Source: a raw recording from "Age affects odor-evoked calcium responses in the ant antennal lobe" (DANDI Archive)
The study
The authors image odour responses in the antennal lobe of living clonal raider ants (Ooceraea biroi), asking whether odour coding differs between young, nurse-like ants (about two weeks old) and older, forager-like ants (about two months old). Stimuli are five general odorants and two alarm pheromones at 3% or 48%, or paraffin oil solvent.

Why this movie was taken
It is one of many recordings, not chosen for its content. A 15-day-old worker received 3% 3-hexanone, a general odorant, triggered from 2.4 to 7.4 s. GCaMP6s reports calcium in Orco-positive olfactory sensory axons in glomeruli. Right antennal lobe; up is lateral, right anterior. Top row: mean of four planes 25-70 µm deep; bottom: four planes 85-130 µm. Left: fluorescence, contrast set per row. Right: dF/F against the first three volumes (dark grey no change, brighter a rise, black a fall). Two-photon, 40 volumes 1.21 s apart, 0-47.18 s; 0.385 µm per pixel. Only 8 of 33 planes are used, so some glomeruli are missed. Planes were aligned in x and y only: depth shifts can cause flicker or bright and dark mottling, and bleaching can cause slow dimming.

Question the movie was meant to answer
Does calcium in the glomeruli change around the odour pulse, and if so where, when and for how long?

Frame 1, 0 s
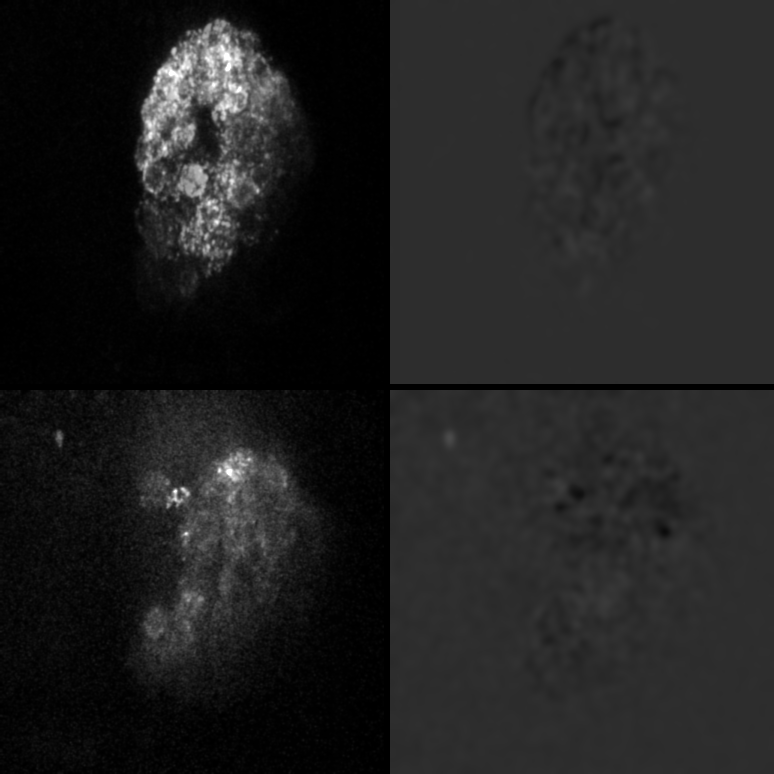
The Orco-positive olfactory sensory axons are at rest in this antennal lobe, with no odour yet. Each sensory neuron runs from the antenna to the brain, and those expressing the same odorant receptor typically converge on one glomerulus, where they synapse with projection neurons and local interneurons. Clonal raider ants have roughly 500 glomeruli, so an odour can be represented by which of them become active. When receptor-Orco channels open, spikes reach the terminals and calcium enters; GCaMP6s reports that entry, with a decay slow enough to outlast the spiking.

In the shallower planes, axon terminals pack into rounded, grainy glomeruli around a dark core that probably contains few labelled axons. Deeper, dim streaks suggest axon bundles passing through the lobe, with a few rounded glomeruli toward its medial end and a small, bright cluster at its posterior edge. Uneven resting brightness may reflect axon density, reporter level, depth or resting calcium, so it does not by itself mean activity.

The dF/F shows only weak mottling and a few small dark spots in the deep planes, none filling a glomerulus, as expected in a volume that helps define the baseline. The test is whether 3-hexanone recruits a few glomeruli, many, or none.

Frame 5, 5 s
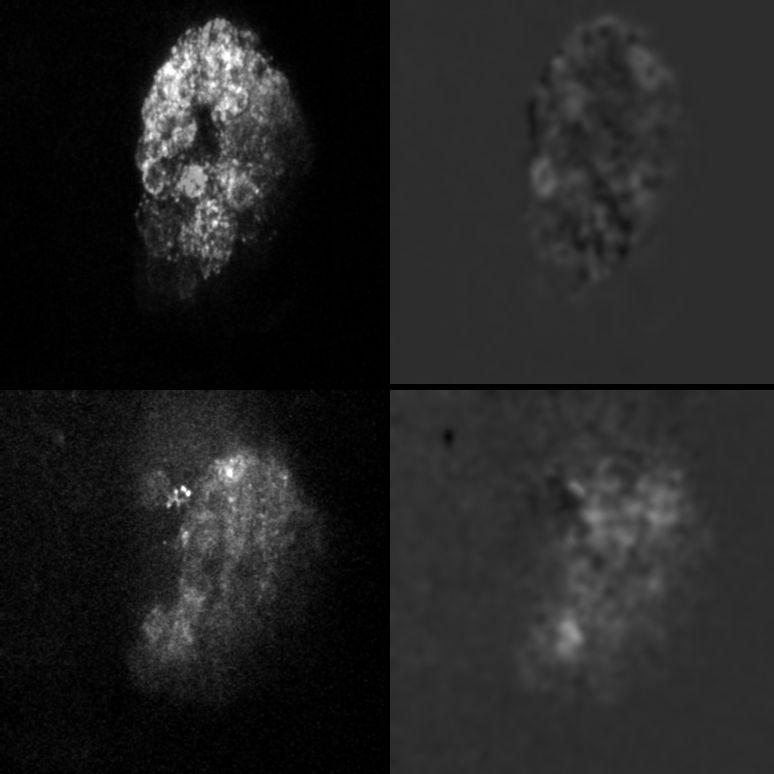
The first calcium signal reaches the lobe between 3.6 and 5 s, some 1.2 to 2.4 s after the valve trigger: sensory axons stay near baseline through 3.6 s, then rise within one volume. That lag would fit odour travel to the antenna plus GCaMP6s rise time. In the deep planes, the signal increases across the lateral and anterior neuropil, by roughly 15 to 20%, and most strongly in a compact patch among the medial glomeruli, by about 45%. The broad part lies where streaks suggested axon bundles, so it could reflect spikes in fibres of passage, blurred glomeruli, or both.

In the shallow planes, most glomeruli do not brighten clearly. One at the posterior margin gains about 20 to 25% in its rim and a similar fraction in its dimmer centre; the rim stands out because it holds more labelled axon. A patch near the anterolateral edge rises weakly.

Movement in depth is the main alternative, but shallow glomeruli keep their shapes. In another 3-hexanone trial of this ant the same deep map rises at the same time, whereas an alarm pheromone trial shows only a few percent change, so odour-evoked calcium is the better reading.

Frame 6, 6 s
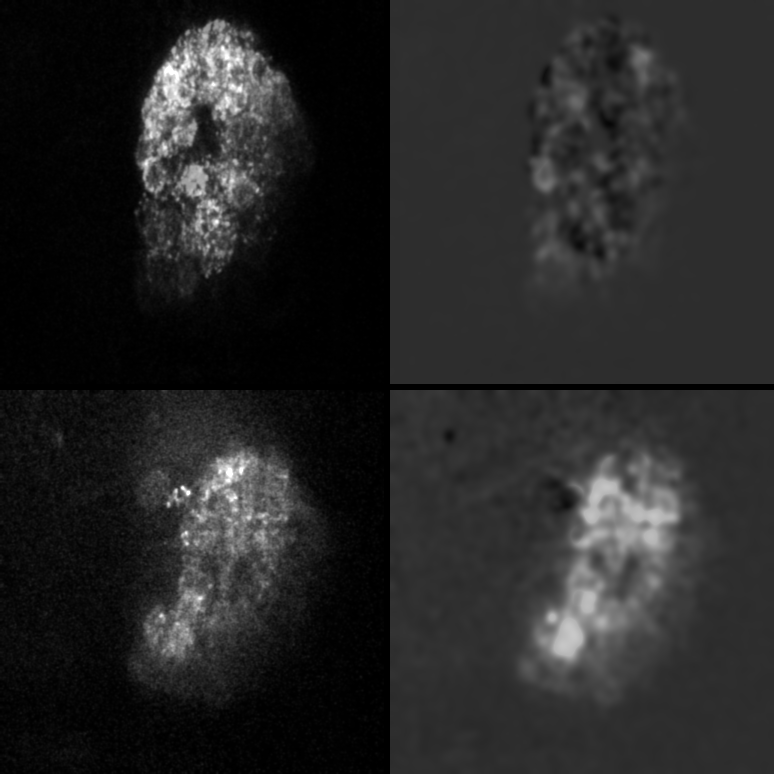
Calcium in the sensory axons is still climbing while 3-hexanone flows, most strongly in the medial deep glomeruli. The patch that led at 5 s about doubles its rise to nearly 100% in the same place and fills out to the size of a glomerulus, with smaller neighbours joining it. Growth over two volumes suits continued spiking and calcium entry, with GCaMP6s lagging behind.

The lateral deep neuropil rises by about 65%. Its long axon streaks become overlaid by grainy terminals and short crosswise bands, as would happen if many terminals brighten at once. The landmarks around them, including the bright lateral neuropil and the rounded medial glomeruli, keep their places, and the posterior cluster is about as bright as before, so a large depth shift is unlikely. The lateral change also has the same layout in another 3-hexanone trial of this ant and is absent with an alarm pheromone. The grainy pattern suggests that terminals, and not only fibres of passage, carry the broad rise; brief jitter may add to the bands.

In the shallow planes, the posterior glomerulus keeps its modest signal and the anterolateral patch remains, while most others show only mottling, so recruitment is uneven with depth.

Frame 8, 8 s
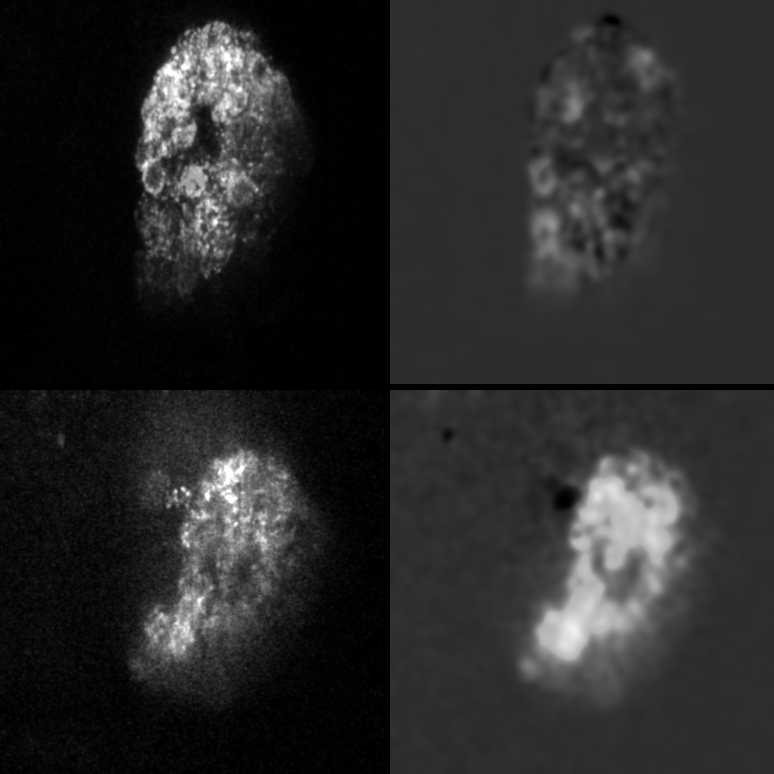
Calcium in the deep sensory axons keeps rising past the valve's closing at 7.4 s. Given the lag at onset, odour may still be at the antenna, and slow GCaMP6s kinetics would also hold the signal up. The leading medial glomerulus is still among the strongest, and its neighbours brighten until they merge with it. The rise now runs along the posterior side into the lateral neuropil, while a central deep patch stays nearer baseline.

In the shallow planes, the posterior rim signal persists and a second glomerulus, medial to it, develops its own rim. With diffuse brightening farther medially and a patch in the posterolateral neuropil, recruitment looks wider than before, though still weaker than at depth.

This stepwise growth in fixed places favours odour-evoked calcium, and shallow glomeruli barely change shape, arguing against a large shift of the whole lobe. But the deep posterior cluster fades and a dark spot appears at the shallow lateral edge, so movement may still inflate the deep lateral rise.

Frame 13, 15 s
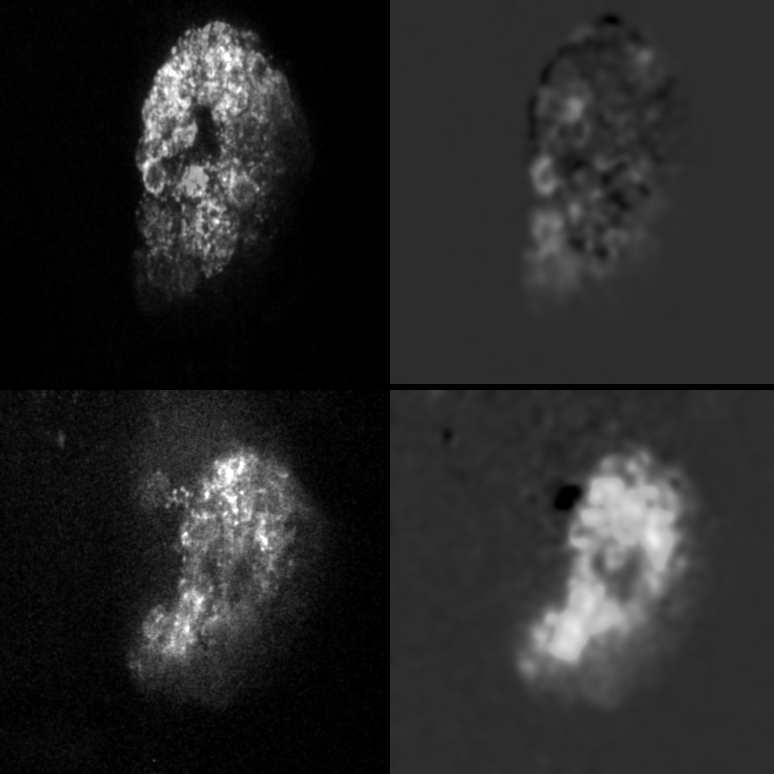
The deep sensory axons reach their peak and are just beginning to recover, although the valve closed 7 s ago. The leading medial glomerulus peaks at about 190% near 10 s, the lateral neuropil at about the same time, and an anterior patch of the deep neuropil at 12 s, about 165%. By 15 s all have lost roughly a fifth, and the leading glomerulus loses its rounded outline. If spiking had stopped with the valve, GCaMP6s should have decayed much further by now, so axons probably keep firing, perhaps because odour lingers at the antenna. In flies, calcium in some sensory axons also stays raised after an odour ends (PMC5960692).

A lasting change in depth could also give a plateau, and the posterior cluster has now darkened. Against this as the main cause, the same map peaks and starts to fall at similar times in another 3-hexanone trial of this ant, and an alarm pheromone trial does not show it. A small depth offset may still add to the rise.

In the shallow planes, the posterior glomerulus keeps its rim signal, its medial neighbour's rim blurs and the anterolateral patch fades, probably partial recovery there.

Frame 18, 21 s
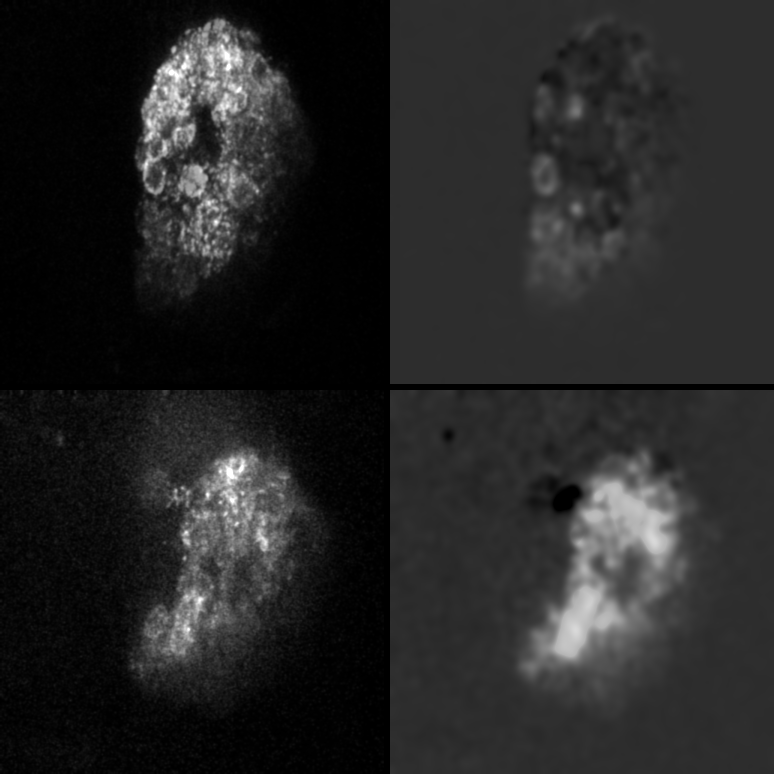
The deep sensory axons continue an uneven recovery, probably as spiking wanes and calcium is cleared from the terminals. Signal recedes first around the leading medial glomerulus: its posterior neighbour, with a bright rim at 16 s, fades by about 18 s, leaving a narrower, still strong band. At 21 s the leading glomerulus stands about 110% above baseline, down from about 150% at 15 s. The lateral neuropil also weakens and breaks into patches. This takes many seconds, longer than GCaMP6s decay alone would explain, so lingering odour or slowly adapting receptors may keep some axons firing.

A simple return of the brain to its starting depth does not explain the decline, because the deep posterior cluster stays dark, with the loss spreading slightly. The falling part is therefore better explained by calcium, with a small lasting displacement or bleaching possible underneath it.

In the shallow planes, the lateral dark spot disappears and several posterior glomeruli show sharper rims, suggesting a small position change there. The posterior glomerulus keeps most of its rim signal, about 25% against about 35% at 15 to 16 s, so its recovery has only started.

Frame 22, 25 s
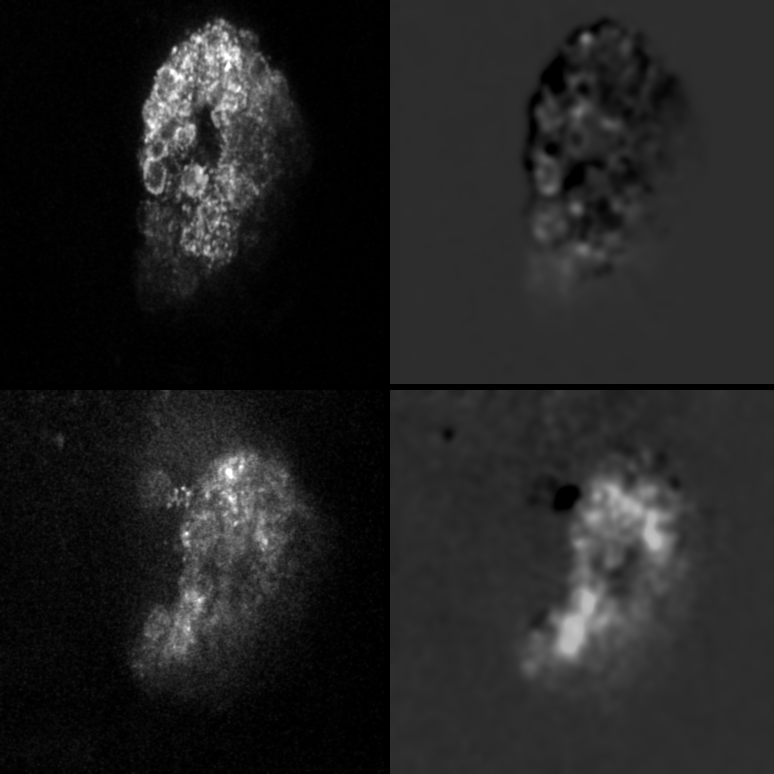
Calcium in the deep sensory axons probably keeps falling as spiking wanes and terminals clear it, and the decline is gradual over all four volumes. Signal drains from the margins inward: the medial band narrows toward the site of the leading glomerulus, the branch anterior to it fades, and the broad lateral rise thins to patches, with one anterolateral focus holding out. These two foci also had among the largest rises at the peak, so they probably mark the most strongly driven axons. The leading glomerulus passes half of its peak at about 23 s, 13 s after that peak.

Tissue movement is increasing too, so not all of the fall can be read as calcium clearance. In the shallow planes, a dark band grows along the posterolateral edge, a bright glomerulus beside the dark core shrinks and dims, and dark patches spread among its neighbours. These losses fall below baseline, so they more likely reflect displacement than inhibition. A new dark spot beside the deep medial band from about 23 s fits this. The shallow posterior glomerulus keeps only a weaker, less complete rim signal, probably partial recovery together with movement.

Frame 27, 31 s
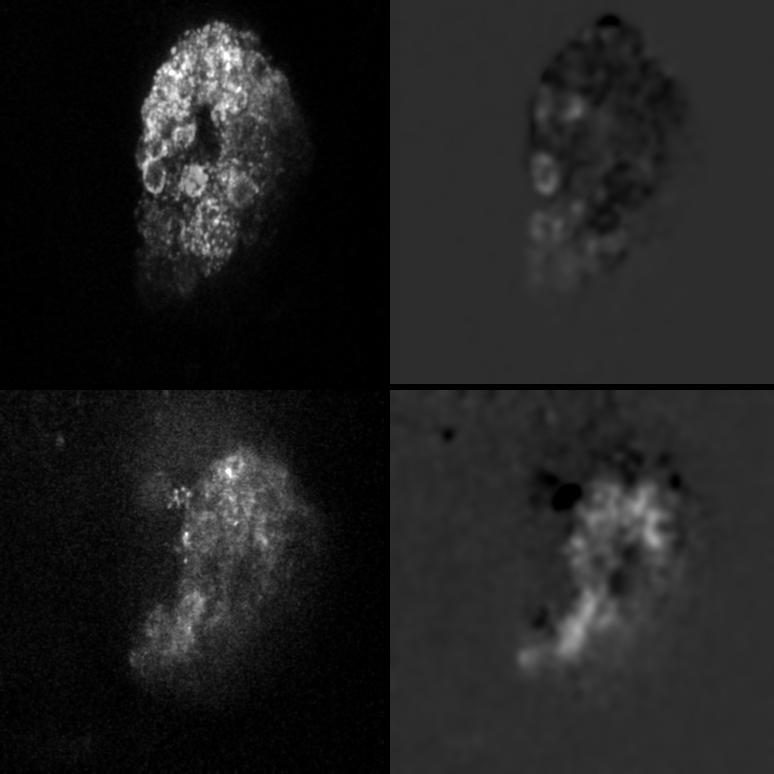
Calcium in the deep sensory axons probably goes on falling as firing wanes and terminals clear it. The medial band dims and narrows, from about 70 to 45% above baseline at its strongest site, the anterolateral focus loses its lead, and the lateral rise thins to patches, yet none has reached baseline more than 20 s after the valve closed.

The shallow tissue first shifts slightly further, then partly moves back toward its starting depth between about 28 and 31 s: the posterolateral dark band shrinks, the glomerulus beside the dark core regains its size and brightness, and another outline appears anterior to it. This return supports displacement, not inhibition, as the cause of those losses. The deep signal keeps falling instead of rebounding with it, which favours calcium clearance, although a central patch slips below baseline around then and the posterior cluster stays dark, so some offset may remain at depth. The faint, even darkening of the shallow lobe could be bleaching.

With less distortion, the shallow posterior glomerulus again shows a complete rim signal of about 20%. That is higher than at 25 s but well below the 35% of 15 s, so movement deepened the dip and a partial recovery lies beneath it.

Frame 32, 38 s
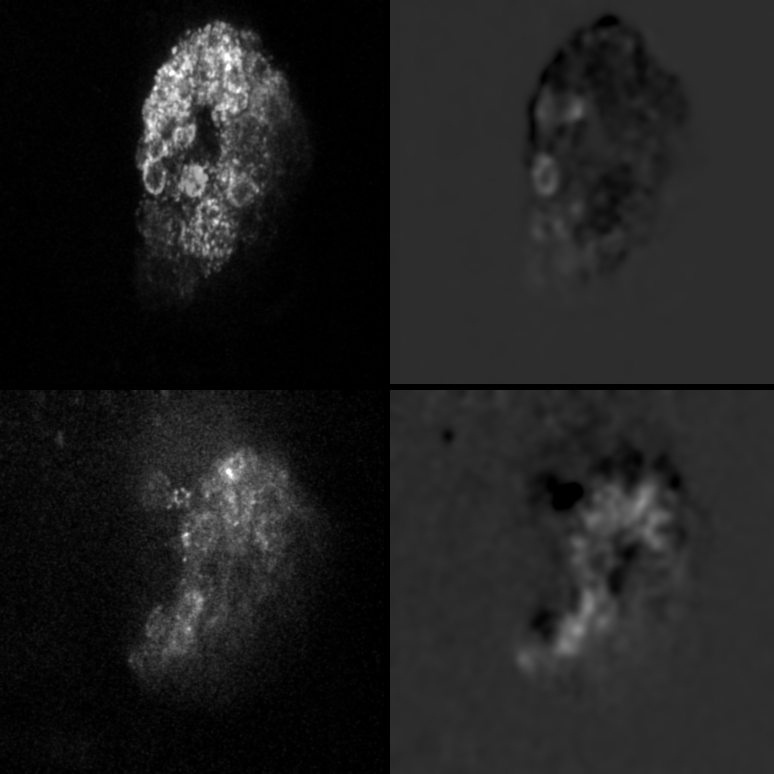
Calcium in the deep sensory axons probably keeps falling, but only slowly: the medial band and lateral patches dim modestly over about 6 s and both stay above baseline 30 s after the valve closed, the medial band by about 30% at its strongest site. GCaMP6s decay alone cannot hold a signal that long. Continued firing is the likelier source, because another 3-hexanone trial of this ant keeps a similar residue at this time, while a small displacement offset may add to it. The central dark patch lengthens, the dark spot posterior to the medial band enlarges, and rounded outlines sharpen along the posterior side of the deep neuropil, as expected if the tissue has shifted slightly; bleaching would also deepen the losses.

The shallow tissue makes two more brief excursions. Dark mottling spreads through many glomeruli at 33 s, eases, returns at 35 s and mostly clears by 38 s, which is too patchy and reversible to suggest inhibition or bleaching. The posterior glomerulus's rim signal weakens and returns with it, so that dip was probably movement too. The weak medial brightening fades more steadily, perhaps true recovery, while a thin dark edge grows along the posterolateral margin, probably a small residual shift.

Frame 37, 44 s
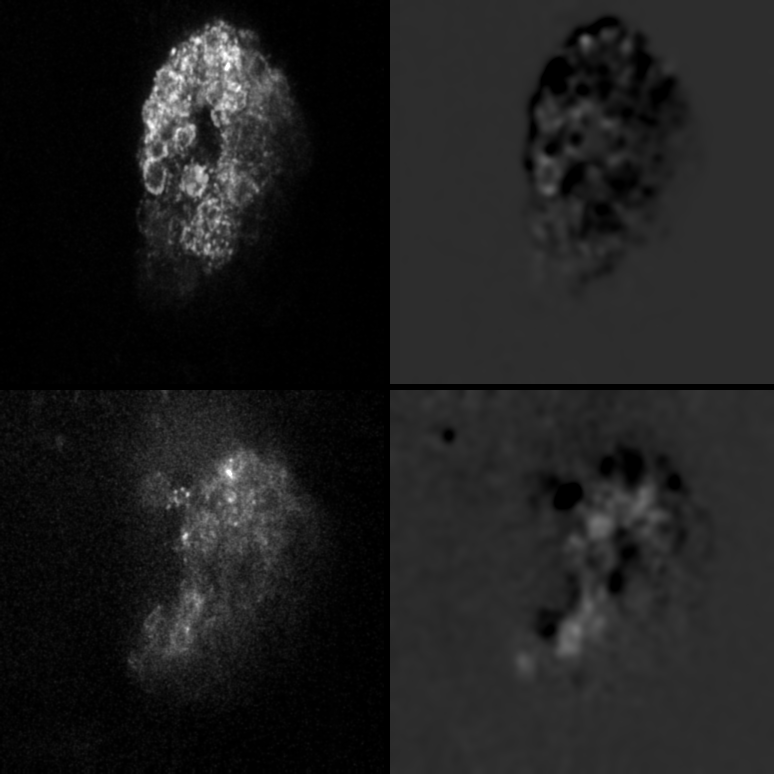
The deep sensory axons are near the end of their slow recovery. Averaged over the deep neuropil, signal crosses its starting level at about 39 s and ends slightly below it, and most of the lateral rise is now within a few percent of baseline. The medial band still stands about 20 to 25% above baseline near the leading glomerulus, 36 s after the valve closed. Because the shallow lobe has also dimmed by about 10%, slow bleaching or drift has probably lowered the reference, so a little calcium could remain where the signal looks flat. A compact patch in the posterolateral deep neuropil stands out from about 41 s, but it hardly brightens; it is left visible as its surroundings fall and losses deepen along the lateral edge, so it need not mean new firing.

The shallow tissue moves again: dark mottling returns by 40 s, eases at 41 s and spreads again by 44 s, while an anterior glomerulus loses its sharp outline. Movement is therefore recurring. The posterior glomerulus's rim signal becomes weaker and patchy as the mottling returns, so its size at any moment depends partly on position, and this weakening cannot be taken as recovery.

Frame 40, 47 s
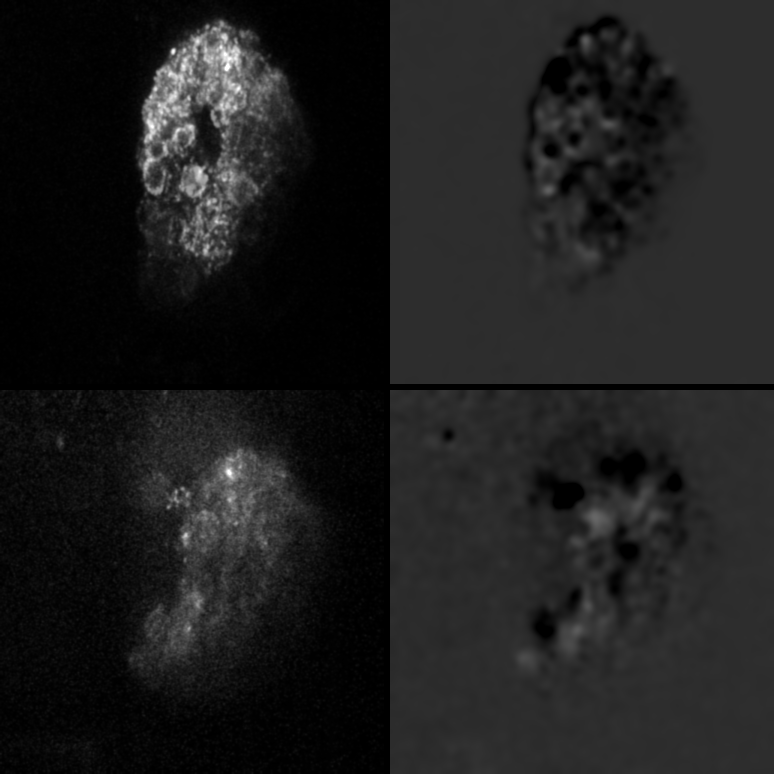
The sensory axons end the recording with recovery nearly complete, and movement and slow dimming now limit what can be said about their calcium. At 46 s the shallow mottling eases and the posterior glomerulus has an even, complete rim; at 47 s the mottling returns and the rim breaks up. That supports position, not firing, as the cause of its recent dips, although a rim still present 39 s after the valve closed could be lasting calcium or an offset.

In the deep planes, the posterolateral patch is most compact when the shallow mottling is strong, which supports displacement there. The medial band dims further, to about 13% above baseline, without a clear rebound, and the lateral neuropil lies at baseline. Streaks are visible again where terminals stood out at the peak, so the grainy texture largely faded with the response.

Overall, an odour response in the deep glomeruli and the lateral neuropil is well supported: the same map appears with the same timing in another 3-hexanone trial of this ant, and no such rise follows an alarm pheromone. What stays open is when firing stopped and how much of the last residue is calcium.

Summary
Orco-positive sensory neurons carry odour signals from the antenna to glomeruli, where spikes let calcium into their terminals and GCaMP6s reports it with a lag. The axons stayed near baseline through 3.6 s. By 5 s, 1.2 to 2.4 s after the 3-hexanone trigger, signal rose in deep medial glomeruli and across deep lateral and anterior neuropil. It grew past valve closing at 7.4 s, peaked at 10 to 12 s (about 190% in the leading medial glomerulus), was falling by 15 s and had halved by about 22 to 23 s, probably as firing waned and terminals cleared calcium. Averaged over the deep neuropil it was back at its starting level by about 39 s, with a weak medial residue at 47 s.

Shallow axons responded less: a posterior glomerulus gained a lasting signal of 20 to 35%, its medial neighbour a briefer one, and most others showed only mottling. Shallow mottling from tissue movement recurred from about 24 s, notably at 27, 33, 35 and after 40 s. A deep posterior cluster dimmed from 7 to 8 s to about half its brightness and never recovered, probably through depth drift.

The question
Yes. Calcium rose in the deep medial glomeruli, with one leading, and across the deep lateral and anterior neuropil: it began by 5 s, was strong at 8 s, had narrowed at 21 s and was weak by 38 and 47 s. In another 3-hexanone trial of this ant the deep map was nearly the same (correlation about 0.9 near the peak) with similar timing, and an alarm pheromone trial showed no such rise. A posterior shallow glomerulus probably also responded (8, 21, 38 s), since it brightened in both 3-hexanone trials and not with the pheromone; its later strength varied with position.

The end of firing stays unresolved. Small depth shifts and bleaching alter the late levels, and no solvent trial was compared.

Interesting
1. The deep signal outlasts the pulse by many seconds, as it does in this ant's other 3-hexanone trial. Odour may linger, or receptors may switch off slowly; in flies some sensory axons also keep raised calcium after an odour ends (PMC5960692). I am fairly sure the decline is slow, but unsure why. Measuring odour at the antenna and recording antennal spikes would separate these.

2. The posterior shallow glomerulus looks brightest at its rim (8, 21, 38 s), but its dim centre gains a similar fraction at first. The rim probably holds more labelled axon, so the pattern need not mean that only rim terminals respond. I am fairly sure of the early rise in both. Co-expressing a calcium-insensitive fluorophore and staining synapses would test it.

3. The deep response is broad. A second ant's deep neuropil also rose widely, starting later, while a third showed only small patches. Ants may differ in sensitivity or in odour delivery, or the imaged planes may cut different glomeruli. My confidence in the cause is low. Repeated odour and solvent trials at several concentrations, with full-depth imaging, would test it.

